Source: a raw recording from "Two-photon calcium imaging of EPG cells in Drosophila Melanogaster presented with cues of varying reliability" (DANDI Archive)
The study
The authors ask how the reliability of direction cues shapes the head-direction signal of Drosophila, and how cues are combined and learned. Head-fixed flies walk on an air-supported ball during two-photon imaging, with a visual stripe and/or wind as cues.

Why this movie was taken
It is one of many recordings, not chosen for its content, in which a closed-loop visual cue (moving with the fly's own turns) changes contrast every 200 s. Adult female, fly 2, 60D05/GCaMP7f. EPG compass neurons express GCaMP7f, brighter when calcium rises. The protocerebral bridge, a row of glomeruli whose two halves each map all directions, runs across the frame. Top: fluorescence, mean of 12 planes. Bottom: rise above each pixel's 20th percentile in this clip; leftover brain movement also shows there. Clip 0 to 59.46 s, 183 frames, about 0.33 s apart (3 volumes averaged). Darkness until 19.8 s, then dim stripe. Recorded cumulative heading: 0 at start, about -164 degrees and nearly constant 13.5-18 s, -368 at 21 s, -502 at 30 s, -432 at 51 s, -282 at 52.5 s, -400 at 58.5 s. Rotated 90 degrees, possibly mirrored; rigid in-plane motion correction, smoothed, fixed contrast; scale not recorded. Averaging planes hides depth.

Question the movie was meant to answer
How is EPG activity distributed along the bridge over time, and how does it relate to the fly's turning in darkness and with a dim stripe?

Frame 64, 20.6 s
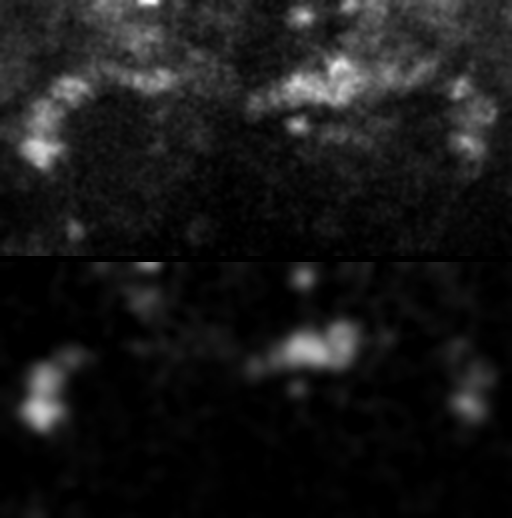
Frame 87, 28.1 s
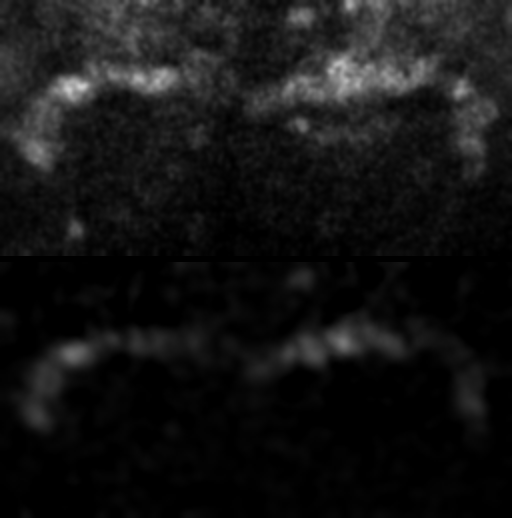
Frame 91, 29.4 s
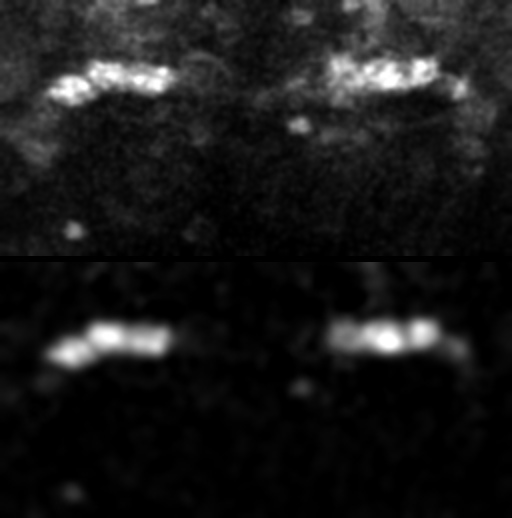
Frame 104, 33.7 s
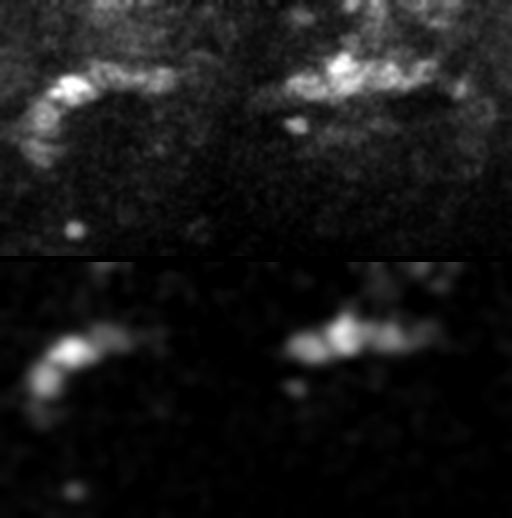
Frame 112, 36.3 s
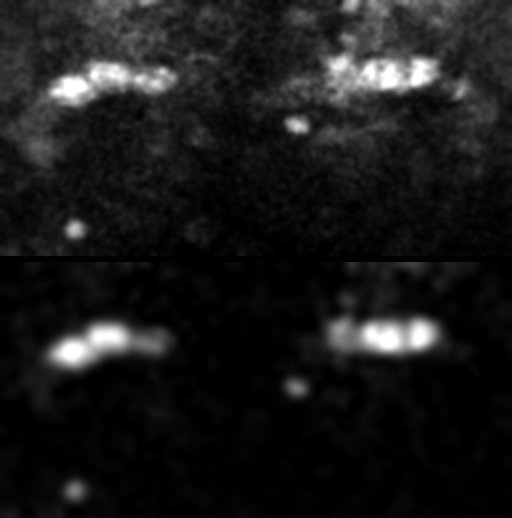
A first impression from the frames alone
EPG bump flattens shortly before the two largest recorded turns under the dim stripe, which go in opposite directions. At 27.4-28.7 s and again near 51.0-51.3 s the paired peaks become dim and broad. Each time a strong bump then forms during a large recorded turn: -133 degrees between 28.5 and 30.0 s, +150 between 51.0 and 52.5 s. A flattened ring attractor should be easier to move, so the collapse could mark a state that permits a large update, a pause before a fast turn, or loss of drive unrelated to turning. The flattening at 51.3 s partly recovers at 51.6 s, before the backward race, so the coupling is not strict. Two events are only a lead.

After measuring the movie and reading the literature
Fly compass signal flattens around two big turns
In one walking fly the bright spot marking its heading in the brain faded to a weak, nearly even glow for about one to two seconds just before or as it made its two largest turns, but in five other flies only 1 of 10 large turns was preceded by such fading.

The test that would make this general came out against it. In five other flies, 1 of 10 turns of 80 degrees or more followed a flattened compass bump, no more often than smaller turns (23 of 180; shift p 0.67). Over all six flies it is 3 of 14 against 28 of 214 (p 0.29), two of the three being the events reported. The deciding test, ball velocity at full rate over the whole session, cannot be run here.

What is seen: the EPG bump, normally one bright patch per bridge half, flattens twice in this fly. These are its two deepest dips, vector strength 0.29 at 28.4 s and 0.37 at 51.3 s against a median of 0.64, and both halves show them. Troughs rise as peaks fall, but evoked signal also drops by about a quarter, so the bump both spreads and weakens. Only the first event is broad, and only the second is followed by an unusually strong bump. In-plane motion does not explain them; averaging planes hides any axial shift. Standing at 14-18 s lowers evoked signal more but leaves the bump's shape.

Timing: in 2 of 2 events the decline starts about a second before fast bump movement. In the first, recorded heading was flat at that time. In the second, the minimum lies inside the 1.5 s heading bin containing the turn. Driving a simulated bump with the recorded path, volume averaging and calcium decay included, gives no deep dip in event 1 and a dip about a second too late in event 2. An unseen sweep within half a second, or wide swings, would be enough, so blur stays a serious rival.

Within this clip the coincidence is tight: none of 38 circular shifts matches it. But the turns were picked after looking, and two turns of about 100 degrees at 18-21 s had no prior dip. Bump strength did not predict the size of the next turn, pooled or in this fly. Elsewhere dips occurred while a fly stood still or turned little.

The cause is untested. My preferred inference is spontaneous weakening of the bump, restored when turning drives the network; fly papers report that EPG amplitude rises with rotational speed. I did not test whether weak cues favour dips. The source paper reports width and amplitude by cue and discards poorly fitted time points; the passages I read contain no turn-aligned analysis. The nearest known result is mouse network gain predicting realignment. What remains new is two spontaneous events in one fly, a lead rather than a finding.

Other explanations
1. Blur from a fast sweep or unseen back-and-forth turning between 1.5 s heading samples, about 22%. For: simulated 133-150 degree sweeps in 0.5 s or less give VS 0.20-0.47; 80-120 degree swings 0.12-0.42. The recorded path alone gives 0.34-0.48 in event 2. Against: that simulated dip comes at 52.2-52.5 s, while VS at the observed minimum (51.3 s) is 0.61; event 1 gives only 0.56-0.59, and the same simulation predicts 0.33-0.50 at 18-21 s, where measured VS stayed about 0.5 or more. Deciding test, 50 Hz ball velocity, cannot be run here.
2. Permissive flattened state enabling a large update, about 10%. For: onset about 1 s before movement, 2 of 2, opposite directions. Against: 1 of 10 large turns in other flies; causal test not possible.
3. Jump, old bump decaying while a new one grows, about 8%. Before/after mixture R2 0.82-0.87 in frames 88-89, 0.70 in frame 87 (0.88 with a uniform part), 0.73-0.76 in frames 156-157. Overlaps with 1.
4. Focus change or artefact, about 5%. Against: both halves flatten, troughs rise, frame 82 control. Axial motion untested, since planes are averaged.

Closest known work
Nearest: PMC10060160 (opened), mouse thalamic head-direction cells. Same: a population-strength dimension (network gain) predicts realignment and drift, and rises with head angular speed. Differs: mouse, total activity, cue-triggered resets. Left as new: only two spontaneous flattenings next to self-made turns in one fly.
PMC9729112 (opened): EPG bump amplitude against rotational speed in Drosophila; no pre-turn flattening in passages read.
PMC5440168 (opened): EPG bump amplitude, not width, varies with angular velocity; low-PVA turns were excluded from turn tracking.
PMC12321575 (source, opened): see above.
PMC10881393 (opened): EPG phase follows virtual rotations; no collapse in passages read.
PMC13450861, PMC9584540 (abstracts only): models of fluctuation and bump number.

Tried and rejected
Constant total activity ('spread, not lost'): my first reading, withdrawn because evoked mean DFF falls by about a quarter. Loss of drive alone: standing lowers mean DFF more without flattening. In-plane registration: no shift. Mapping or baseline choice: dips survive normalised and unnormalised DFF and each half alone. VS against turn size at lags -3 to +3 s: no effect, all p above 0.13. Large turns preceded by dips more than small ones: no. Limits: 1.5 s heading, hand-drawn midlines, non-bridge cells near some paths, threshold-dependent counts, 60 s per fly. Averaging three volumes can blur a sweep within 0.33 s and was included in the simulation; averaging planes hides axial motion; the DFF baseline is set within the clip.

